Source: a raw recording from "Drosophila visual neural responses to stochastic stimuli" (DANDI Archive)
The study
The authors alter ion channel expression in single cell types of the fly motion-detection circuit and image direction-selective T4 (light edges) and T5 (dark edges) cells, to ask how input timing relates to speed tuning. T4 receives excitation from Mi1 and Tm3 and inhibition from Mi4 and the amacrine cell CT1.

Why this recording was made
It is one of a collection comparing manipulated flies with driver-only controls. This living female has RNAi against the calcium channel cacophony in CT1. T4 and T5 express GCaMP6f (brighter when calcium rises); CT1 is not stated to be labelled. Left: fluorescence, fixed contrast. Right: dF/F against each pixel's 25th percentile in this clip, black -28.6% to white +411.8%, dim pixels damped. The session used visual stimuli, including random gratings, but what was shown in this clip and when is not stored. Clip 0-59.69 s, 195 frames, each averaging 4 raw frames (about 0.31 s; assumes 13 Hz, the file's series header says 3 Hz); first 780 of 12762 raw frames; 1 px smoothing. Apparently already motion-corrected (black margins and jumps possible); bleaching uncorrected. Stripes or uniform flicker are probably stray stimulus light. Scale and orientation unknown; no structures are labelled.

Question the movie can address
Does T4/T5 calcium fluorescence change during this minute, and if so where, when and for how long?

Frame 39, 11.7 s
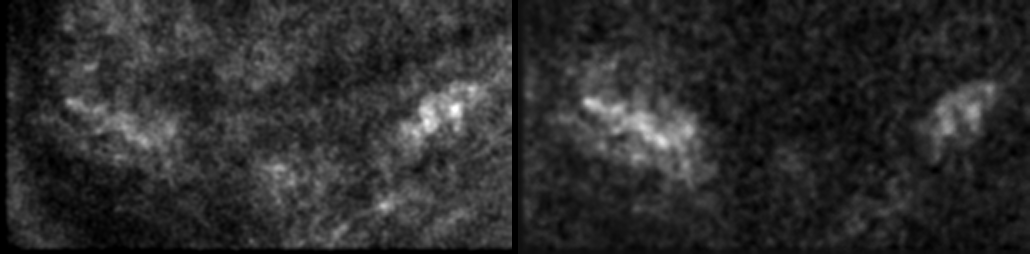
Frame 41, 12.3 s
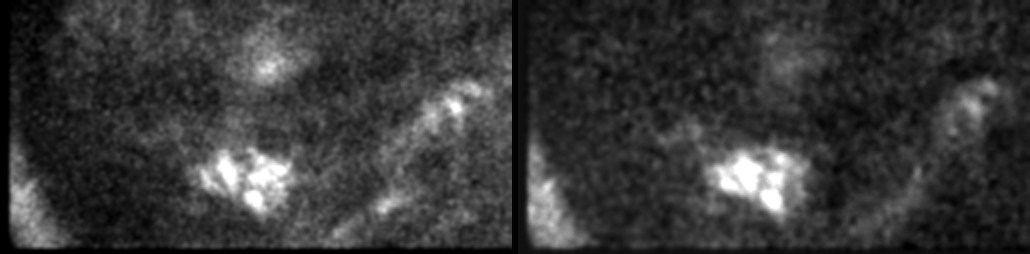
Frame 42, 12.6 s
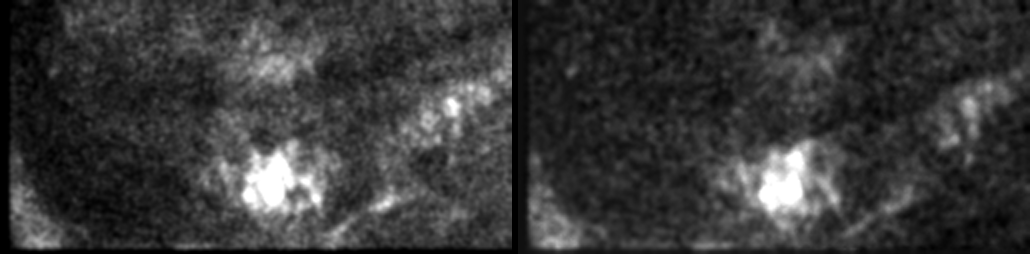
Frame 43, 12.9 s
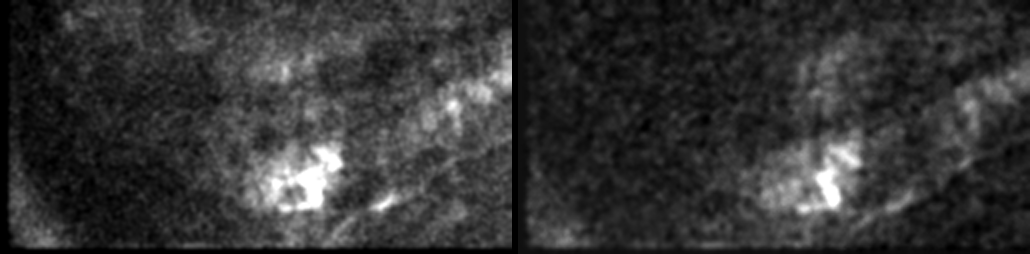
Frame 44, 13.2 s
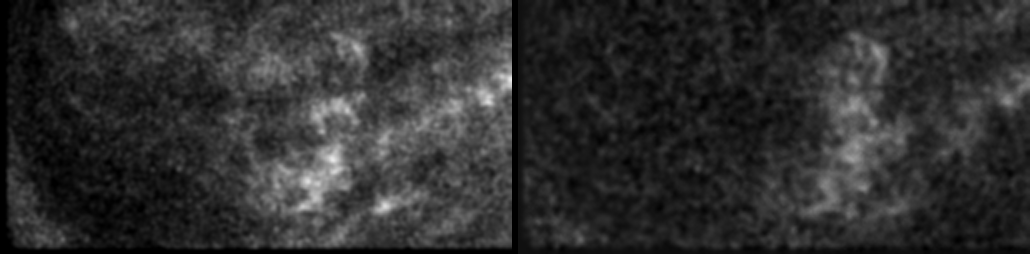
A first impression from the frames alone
The wedge responds around sweeps 1 and 3 but not 2 and 4, whatever the direction: a possible T4 (light edge) versus T5 (dark edge) split. Seen: the wedge brightens at 8.3-9.8 and 12.0-13.2 s (about 240%), at 33.0-35.4 s (about 150%) and again from 56.9 s. It stays dark at 24.0-24.6 s and at 46.8-47.7 s. Sweeps 1 and 3 run in opposite directions, so the wedge follows something other than direction. Established: T4 and T5 prefer light and dark edges, and the dendrites of each type lie in a different neuropil, where the direction subtypes are intermingled. Inference: the four sweeps may be two directions times two edge polarities, and the wedge may be a dendritic neuropil of only one type. The notes treat the wedge as unexplained. It still responds at 57 s, after the late tissue shift, so lost focus does not easily explain its silence in sweep 4.

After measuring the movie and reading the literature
A light-edge-only region among fly motion cells
In five of five flies where it could be measured, one corner of the imaged fly brain lights up when the screen brightens, apparently as a bright edge crosses it either way, but barely when it darkens, as expected if the corner holds the input branches of light-edge motion cells (T4).

What cannot be tested comes first: there is no stimulus log, stain, scale or single-type driver, and the source paper could not be opened. Both the neuropil and the edge polarity are therefore inferred.

The observation holds. The wedge in the lower-left corner brightens strongly in sweeps 1 and 3 and hardly in 2 and 4: 3.08, 0.07, 2.02 and 0.22 dF/F after subtracting dark pixels, with a quiet SD of 0.063. Other tissue responds in the silent sweeps. Wedge baseline is unchanged and drift is under a display pixel. Sweeps 1 and 2 cross the tissue one way, 3 and 4 the other.

The first reader guessed two directions times two polarities. The pixels support this: the darkest ones step up at sweeps 1 and 3, stay up, and step down at 2 and 4, in five of five testable flies. Leaked light from a screen filled by a light edge and emptied by a dark edge would do this.

The wedge favours the brightening sweeps in the same five of five flies, including both testable driver-only controls, so CT1 manipulation is not needed. A sixth movie moves too much. With stray light removed, the wedge is exceptional in four of five: 0 of 93, 1 of 49, 3 of 259 and 1 of 165 equal-area patches are as ON-biased. In rec_15982768 it is not, with 13 of 102.

Averaging four frames, 1 px smoothing and the fixed display range could blunt peaks but not produce alternation. The one-minute excerpt holds one full cycle, so within-fly repetition is limited to the start of the next. Repair of lost parts touches a peak in two other flies.

An ON-only region active in both directions fits T4 dendrites in the innermost medulla (PMC5582866). I give 80% to an ON-selective T4 compartment and 65% to medulla dendrites. Several results weigh against. The wedge's lack of direction preference is not distinctive at patch scale, and most tissue is somewhat ON-biased. A plateau of 0.47 at 26.5-31.5 s, weaker in the other four flies, comes while the screen seems dark. Sweep 4 gives a small rise of about 5 SDs. No matching OFF-only layer is seen in the main movie, so only the T4 half of the proposed split is supported.

The biology is already known. A related study opens T4/T5 sessions with ON and OFF edges to sort cells (PMC13211874), so this is probably routine probe data. What remains useful is that stray light can recover edge polarity in unlabelled files.

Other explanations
1. Stray light itself brightens the wedge (about 2%). For: it rises in the same sweeps. Against: the step is tens of raw units, field-wide and about 12 s long; the wedge transient exceeds 350 units over the corner, is over in 1-2 s and is absent while the screen stays bright.
2. Lost focus or motion hides sweeps 2 and 4 (about 2%). Against: unchanged baseline, sub-pixel drift, shifted ROIs agree, repeats in four flies.
3. Another T4-rich compartment, such as axons, cell bodies or an ON-biased lobula plate region (about 15%). For: no anatomy; direction index does not discriminate; in rec_15982768 the wedge is not exceptional. Against: in 4 of 5 flies few or no other patches are as ON-biased.
4. T5 dendrites in the lobula (about 3%). Against: it follows brightening.
5. An effect of cacophony RNAi in CT1 (about 2%). Against: 2 of 2 testable driver-only controls show it.
6. Not strictly ON-only (about 20%, not exclusive). For: the plateau in the second half of the sweep-2 epoch, means 0.47, 0.27, 0.23, 0.09, 0.14 in the five flies and about 0 after sweep 4; rises of about 5 SDs in sweep 4 (main) and 0.45 dF/F in sweep 2 (rec_15983105). It may instead be a light edge elsewhere in the visual field.

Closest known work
PMC5582866 (Haag et al. 2017; opened, passages), the nearest. Same: T4 dendrites lie in the most proximal medulla layer and T5 dendrites in the innermost lobula layer; T4 responds to brightening, T5 to darkening. Differs: the lobula plate was recorded, without a comparison against a dendritic layer in one field. Left as new: nothing in the biology; only the recovery of edge polarity from stray light in these unlabelled files.
PMC13211874 (C2/C3 feedback; opened, passages). Same: T4/T5 recordings begin with ON and OFF edges in four directions, used to sort terminals. Differs: terminals only, other genotypes, 20 deg/s.
PMC8371135 (contrast opponency; opened, passages). Same: states that T4 and T5 dendrites respond to ON and OFF motion respectively. Differs: about T5 inputs.
PMC5047565 (diagonal motion; abstract only). Same: direction layers of T4/T5 terminals. Differs: no polarity split by neuropil.

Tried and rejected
Fixed-ROI artefact: shifted masks agree. Focus and drift: no matching change. Stray light as the signal: too small, long and field-wide. Direction-neutrality as the wedge's signature: tested and rejected, patches elsewhere have median absolute direction index of only 0.14-0.30. The -0.73 direction index of rec_15983105 became -0.01 with windows that include its 8-10 s peak. Pure OFF region: none in the main movie; 0, 0, 7 of 259 and 13 of 165 patches below -0.5 in the others, not examined further. Mi1 slowpoke movie discarded for motion. Black lost parts fall on sweep 1 in rec_15983058 (frames 40-43) and sweep 3 in rec_15983404 (frames 111-112), so those peak sizes are less certain. Wedge ROIs in the other movies were drawn by hand.

